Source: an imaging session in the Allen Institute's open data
# At the top of layer 2, each kind of picture wakes different cells

Just under the surface of the mouse's primary visual cortex (V1) lies a sheet of excitatory neurons that are almost always quiet. In this session the typical one produced 24 visible bursts of activity in an hour. Either classical test would have made the sheet look mostly blind: 16% of the cells were tuned to full-screen moving stripes, and 14% had a receptive field that flashed spots could map. Yet 86% of the detected cells responded reliably to something. Each time the kind of picture changed, most of the active cells fell silent and others took over. Even shrinking the same stripes to a patch replaced most of the responders. When a stimulus came back, up to three quarters of an hour later, so did its cells.

All measurements below come from one hour in one mouse. Published work is cited as such. The mechanisms are interpretations, since no inhibitory cell or synapse was recorded and nothing was manipulated.

## The tissue and the experiment

Layer 1 of the cortex is a mesh of axons and dendrites, called neuropil, with almost no excitatory cell bodies. Beneath it begin the pyramidal cells of layer 2, which combine visual input from deeper layers with input from their neighbours and from other areas. Earlier work in anaesthetised mice found that about half of the cells at 150 µm depth respond to drifting stripes, against about 90% in layer 4 (O'Herron and colleagues, eNeuro, 2020). This session lies shallower still, across the border between layers 1 and 2.

The mouse was a five-month-old male whose excitatory neurons made the calcium indicator GCaMP6s. A two-photon microscope imaged six planes, from 50 to 130 µm deep, six times a second. Counting cells seen in two planes only once left 497 neurons. The border was plain: 3 cells lay at 66 µm, 21 at 82 µm, 85 at 98 µm, 157 at 114 µm and 231 at 130 µm. Many other cell bodies in the images were not picked out, probably including the least active, so all fractions refer to detected cells.

The mouse was awake and head-fixed, had no task and was free to run, which it did 38% of the time. It saw five kinds of stimulus: drifting stripes (gratings) filling the screen, the same gratings confined to a patch, small flashed bright and dark spots, 118 photographs at about three a second, and a two-minute film. All but the photographs came in two widely separated blocks. There were also five minutes of grey screen and a short loop of 12 photographs.

## The cells are quiet, but most answer something

A transient here means a rise in a cell's fluorescence that stands well clear of noise. It probably marks a burst of spikes, so isolated spikes go uncounted. The median transient brightened the cell by roughly 35–45% and lasted 1.8 seconds. The middle half of the cells produced between 14 and 45 in the hour, and at an average moment only 2.3% of the population, about 11 cells, was active. The largest tenth of the transients carried 53% of their summed signal.

This sparse activity was tied to the screen. Responses repeated more reliably than chance in 48% of cells for the film, 41% for photographs, 18% for the patch, 16% for full-screen gratings and 14% for spots. Nearly half of all cells, 233, passed the test only for film or photographs. Some of these responses were faint, and counting only clear transients lowers the share that answered anything from 86% to about 75%. A clearly film-driven cell typically exceeded half its peak response for just 3 of the 120 seconds, yet fired at its best moment on at least three showings out of four.

Such behaviour is expected of a cell that rests far below threshold and crosses it only for a particular combination of inputs. Natural scenes may succeed more often simply because they offer more combinations.

## Each kind of stimulus recruits its own small group

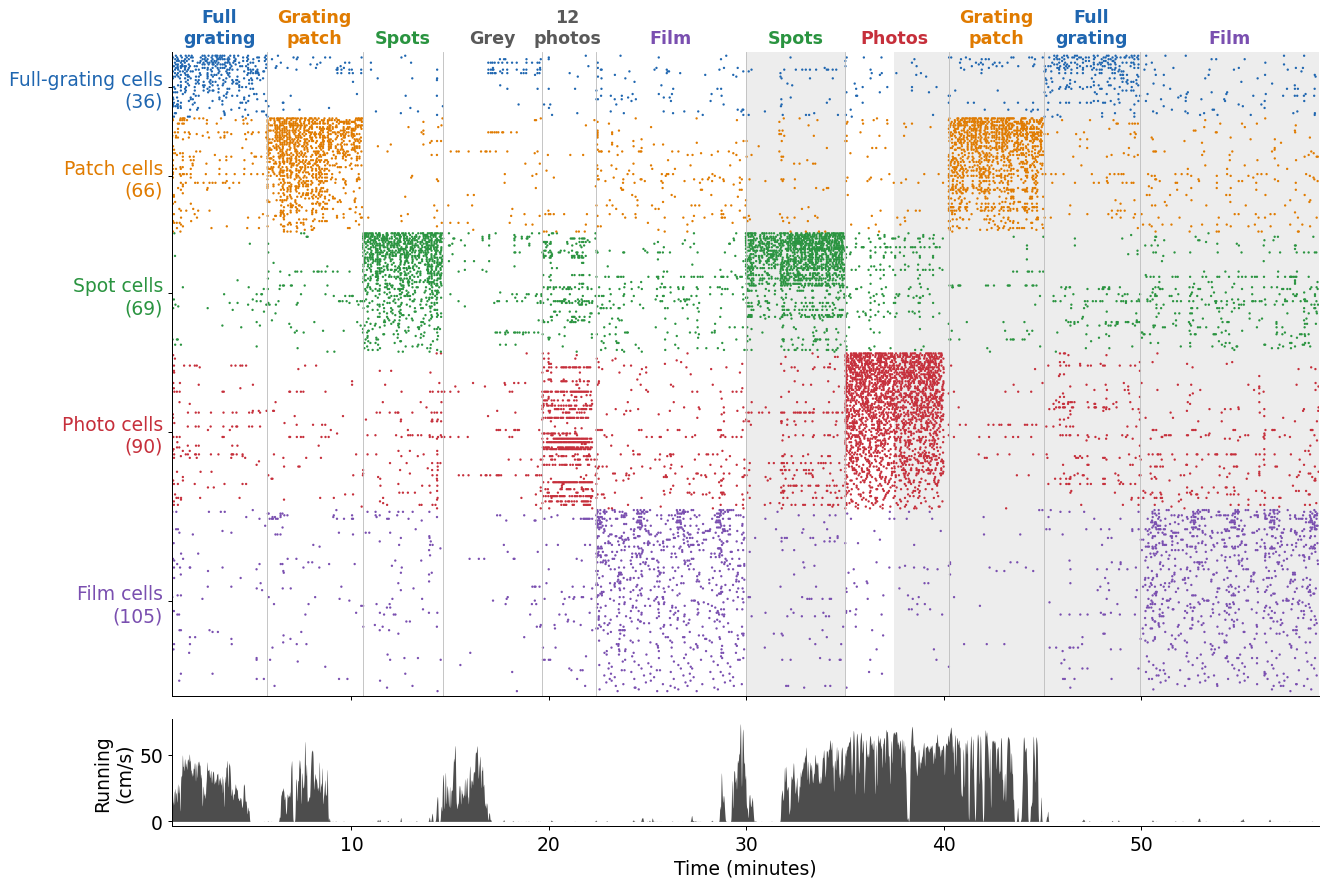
Each dot is a transient and each row is one of 366 cells active enough to be assigned a favourite kind of stimulus. Cells were grouped by the first showing of each kind, so the shaded periods are an independent test. For photographs, the second half of the block served as the test.

In the test periods 82% of cells kept their favourite, against 22% by chance. Patch cells produced 3.6 transients a minute when the patch returned, and between 0.11 and 0.25 during the other four kinds. Across cells, activity in two blocks of the same kind correlated at 0.92 for spots, 0.91 for the patch, 0.80 for the film and 0.66 for full-screen gratings. Between different kinds the correlations lay between −0.19 and 0.18. This sheet had no sizeable group of lively cells that answered everything.

Slow drift of the tissue cannot explain a pattern that leaves and returns. Nor can behaviour: among the four repeated kinds, favourites found during running held during stillness in 74% of cells, against 28% by chance. The groups were intermingled, with 22% of a cell's nearest neighbours sharing its favourite where random placement gives 23%.

Much of the turnover follows particular content, since each test repeated the same material. Activity during one minute of the film correlated at 0.66–0.83 with the same minute in the other block, but at only 0.22–0.26 with the film's other minute. The loop of 12 photographs correlated at just 0.34 with the full set. A film cell is therefore mostly a cell whose trigger happens to occur in this film.

Spots mapped a receptive field in only 70 cells, of which 43 preferred dark and 27 bright. The others need not lack one, because a small spot may be too weak to trigger a burst. About a quarter of the 70 were tuned to either kind of grating, no more than among the cells at large, although a grating sweeps bright and dark bars across the same region again and again.

The picture should not be read as five cell types. Small groups overlap little even when drawn at random. Of cells that reached one transient a minute for any kind of stimulus, 79% did so for only one kind, and independent draws would give 72%. The clearest departure from independence was that patch cells were seldom photograph cells (4 against 17 expected) or spot cells (2 against 10). Spot and photograph cells overlapped more than expected (25 against 15), though not among the most active cells. One guess is that cells differ in their need for sudden change or sustained motion. Size probably matters too, since full-screen grating cells overlapped with photograph cells at chance (10 against 11). A high threshold, and an indicator that favours bursts, would turn such graded differences into nearly all-or-none membership.

## Enlarging a grating replaces most of the responders

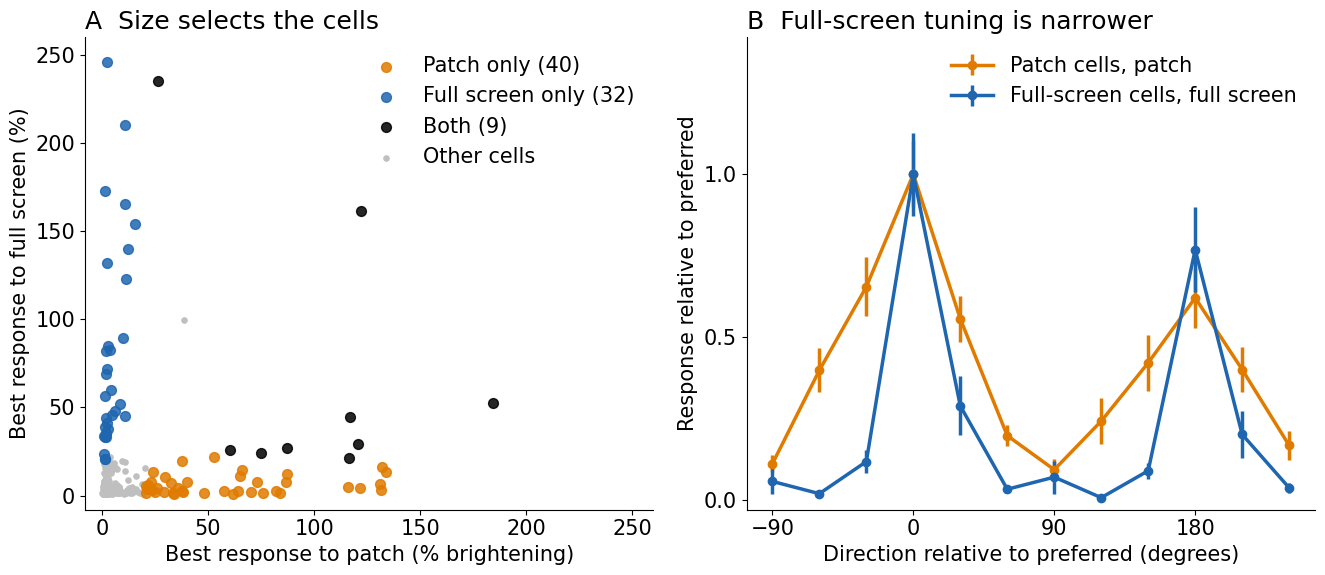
Forty-nine tuned cells responded strongly to the patch, brightening by more than 20%, and 41 responded strongly to the full screen. Only nine did both (panel A). When its best grating grew to fill the screen, the median patch cell kept 8% of its response, and 46 of the 49 lost more than half. The reverse was nearly as stark. The median full-screen cell gave 4% of its response to the patch, and 33 of the 41 lost more than half.

Bulk activity hides this exchange. The average over all cells was only about 30% lower for the full screen. The surrounding neuropil, in layer 1 as in layer 2, kept 70–80% of its patch response.

The two groups also described the stimulus differently (panel B). Turning the motion 30° from the best direction left patch cells with about 60% of their response, but full-screen cells with 20%. A twofold change in stripe width left 40% and 4%. Seven of the nine cells that answered both sizes accepted fewer gratings at full screen, which hints that some of the narrowing happens within single cells. Oddly, 15 of the 49 patch cells preferred the same one of the 12 directions, a bias present in both blocks and shared by only 2 full-screen cells.

The silencing of patch cells is surround suppression. Other work attributes it in part to somatostatin interneurons, which respond to large stimuli and inhibit pyramidal cells (Adesnik and colleagues, 2012). Running has been reported to weaken it markedly (Ayaz and colleagues, Current Biology, 2013). Here it stayed strong in both states: the pooled full-screen response of patch cells was 27% of their patch response at rest and 34% during running.

The full-screen cells may be those whose excitation, gathered along an extended and precisely oriented contour, outgrows that inhibition. This would explain both their need for size and their narrow tuning. Two plainer explanations remain open. A small patch physically contains a wider spread of orientations and stripe widths, and some full-screen cells may look at places outside the patch. The exchange is also incomplete. Nine shared cells are more than the four expected by chance, and a read-out of orientation trained on one size was right on 53–64% of trials of the other. That is below the 79–92% reached within a size, but far above the chance level of 17%.

## During running the background falls and responses rise

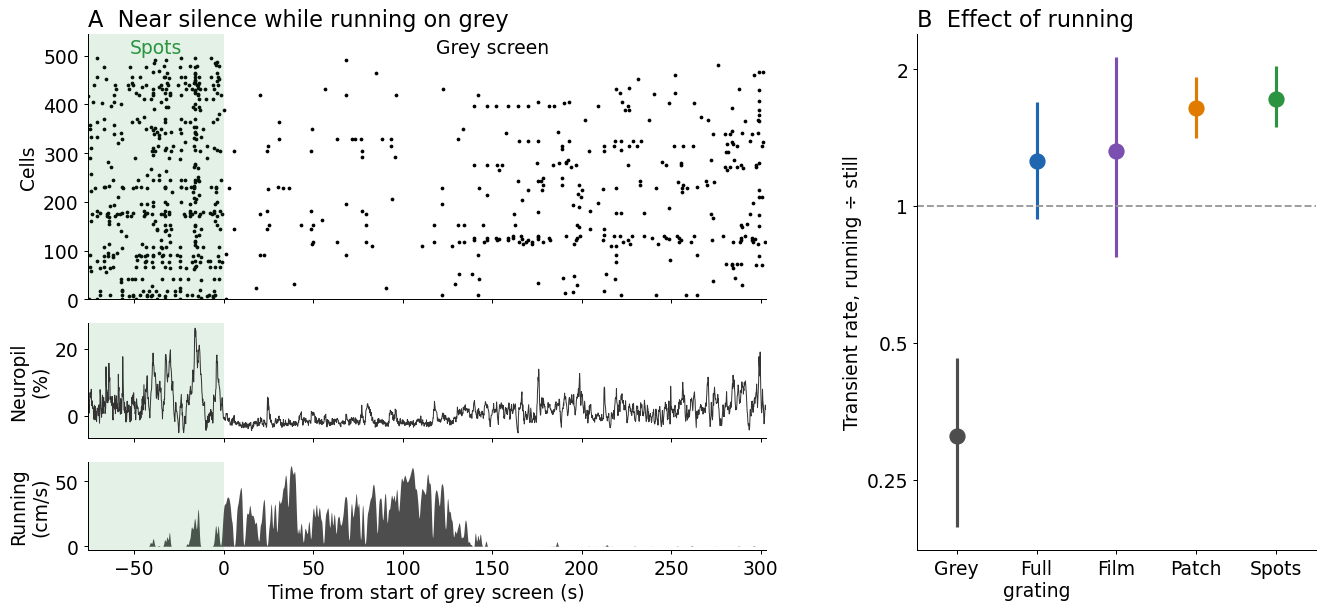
The sheet was quietest when the mouse ran in front of a grey screen (panel A). In 136 seconds of such running, only 30 of the 497 cells produced any transient. The rate was 0.06 per cell per minute, and it rose to 0.20 once the mouse stopped. Fluctuations of the neuropil more than doubled at rest, from 1.1% to 2.5% of its brightness.

With something to see, running had the opposite effect (panel B, with 95% intervals). Transients became 1.6 times as frequent for the patch and 1.7 times for spots. For the film and full-screen gratings the factor was about 1.3 and not distinguishable from no change. Responses to a cell's best grating grew from 31% to 69% brightening in patch cells. In full-screen cells they grew from 53% to 92%, though nearly all of those running trials fell in the first block. The lower background and larger response compound. At rest the patch doubled population activity relative to the grey screen, whereas during running it raised it elevenfold.

Larger visual responses during running are well established. Effects on baseline activity vary between studies, from an increase (Ayaz and colleagues) to weak and mixed changes (Dipoppa and colleagues, Neuron, 2018). The latter study found that running on a grey screen activates somatostatin interneurons. Such inhibition, together with the loss of the slow shared fluctuations of rest, could keep these shallow cells from reaching threshold by accident.

The silencing rests mainly on one running bout, which filled the first half of the grey period, so recovery from the preceding stimulus is a rival explanation. Brief grey pauses elsewhere favour a real effect of state. Thirteen seconds of running contained no transient in any cell, whereas two pauses at rest, totalling 15 seconds, contained 20. Running and pupil dilation went together, so either locomotion or arousal could be responsible. Gaze also contributed: the boost to receptive-field responses to spots shrank from 2.5-fold to 1.7-fold when eye position was matched.

## Activity halves as photographs repeat, sparing the best responses

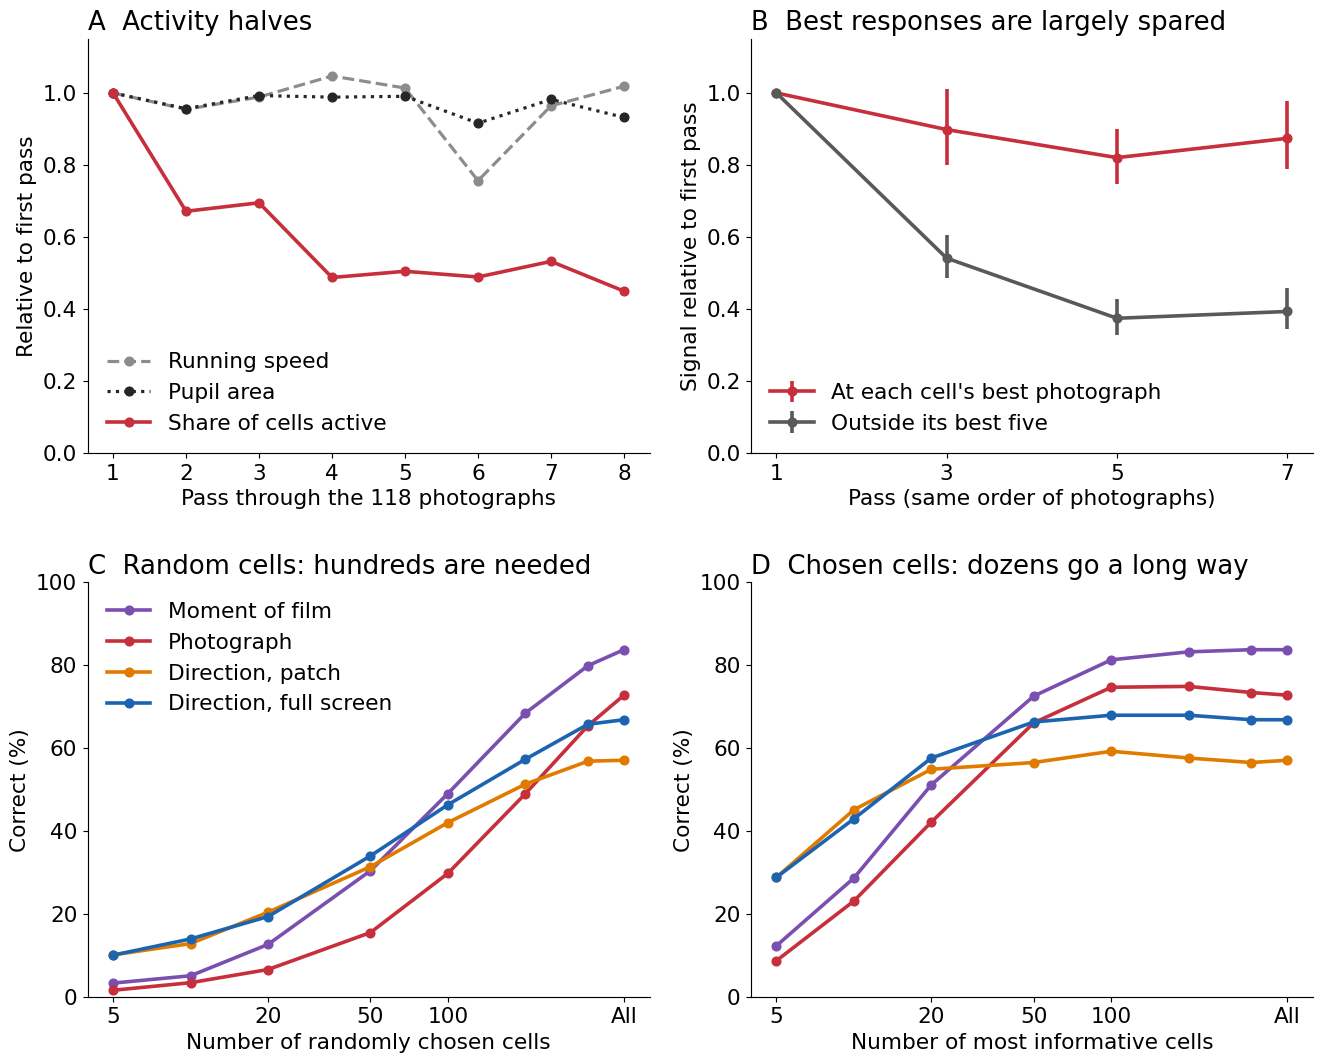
The mouse ran almost without pause through eight passes of the photographs, which held its state unusually constant. On the first pass 7.4% of cells were active at a time. By the fourth, two minutes later, the share was 3.6%, and it stayed near there (panel A). Running speed on those two passes was 54 and 56 cm/s, and pupil area differed by about 1%.

The loss was selective (panel B). Among 151 clearly driven cells, the signal at each cell's best photograph was still 87% of its first value on the seventh pass. The signal outside its best five photographs fell to 39%. The upward step that the best photograph evoked did not shrink at all, which makes fading of the indicator an unlikely cause. The population identified the photograph on 66% of presentations in the first pass and 75% in the last. It had shed half its activity with no measurable loss of accuracy.

Other stimuli also opened with a surge. When the patch followed, 6.5% of cells were active in the first 15 seconds, falling to 2.9% over the next two minutes. The surge did not require running: in the first film block, begun at rest, the share fell from 4.3% to 1.9%. The two final blocks, however, opened without one.

A slowly building inhibition or a rising threshold would remove weak responses first, as seen here. The session cannot say whether the circuit grew familiar with these particular photographs or adapted to sustained stimulation in general.

## Cells with the same preference fluctuate together

A cell's response to the same grating varied from trial to trial, and cells with closely similar tuning varied together. Among patch cells, these fluctuations correlated at 0.43 in 80 similarly tuned pairs. After allowing for running, pupil size, gaze and time in the block, the correlation was still 0.30, compared with 0.03 for dissimilar pairs and 0.05 for shuffled trials. Similarly tuned full-screen cells correlated at 0.20.

Dissimilar cells are seldom driven at the same time, which exaggerates the contrast. Counting only gratings that drove both partners, similar patch cells still led, at 0.33 against 0.13. Among full-screen cells, where few dissimilar pairs qualified, the difference all but vanished (0.28 against 0.25).

The partners were no closer than other pairs, typically half the width of the imaged field apart, so light spilling between neighbours does not explain it. On the grey screen the same patch pairs barely correlated (0.01). Only about one patch cell in seven produced any transient there, too few to tell whether partners also fire together spontaneously.

Similarly responding cells in mouse V1 are known to be preferentially connected (Ding and colleagues, Nature, 2025). Such connections could amplify a chance fluctuation across a small scattered group, provided the stimulus has already brought its members near threshold. Shared input from deeper layers would produce the same result.

## The scene is legible from hundreds of random cells, or dozens of the right ones

Because each cell speaks so seldom, a small random sample usually says little (panel C of the last figure). Twenty random cells placed a moment of the film to within a second on 13% of occasions, against 2.5% by chance. A hundred cells reached 49%, and the whole population 84%. For naming one of the 118 photographs, a hundred cells gave 30% and the whole population 73%. That fell to 41% when the read-out had to transfer to a different order of photographs, partly because the slow calcium signal carries over from preceding pictures. Grating direction, one of 12, was read correctly on 42–46% of trials from a hundred cells and on 57–67% from all.

The information was concentrated in a minority (panel D). The 50 most informative cells for each stimulus, chosen on separate trials, reached 73% for the film and 66% for the photographs. The best hundred did about as well as the whole population. For grating direction, just 20 chosen cells gave 55–58%.

The responses came promptly. Spot responses reached half their height in about 0.2 seconds, equally for dark and bright. Grating responses took 0.35–0.40 seconds, with no reliable difference between patch and full-screen cells. These times include the indicator's own delay, and the imaging was too slow to establish an order of firing across depth.

The code did not need an aroused animal. The mouse sat still with a small pupil through nearly all of the film. Even in the last nine minutes, as its gaze slowly wandered, the moment of the film could be read 82–83% of the time.

If this patch of cortex is typical, a neuron listening to the top of layer 2 would need hundreds of randomly drawn inputs to follow a scene, but only dozens of well-chosen ones for a given stimulus. Each burst it receives is highly specific, pointing to a particular feature and often to how far that feature extends. At least part of the apparent unresponsiveness of these shallow cells then reflects how few pictures an experiment usually shows them.

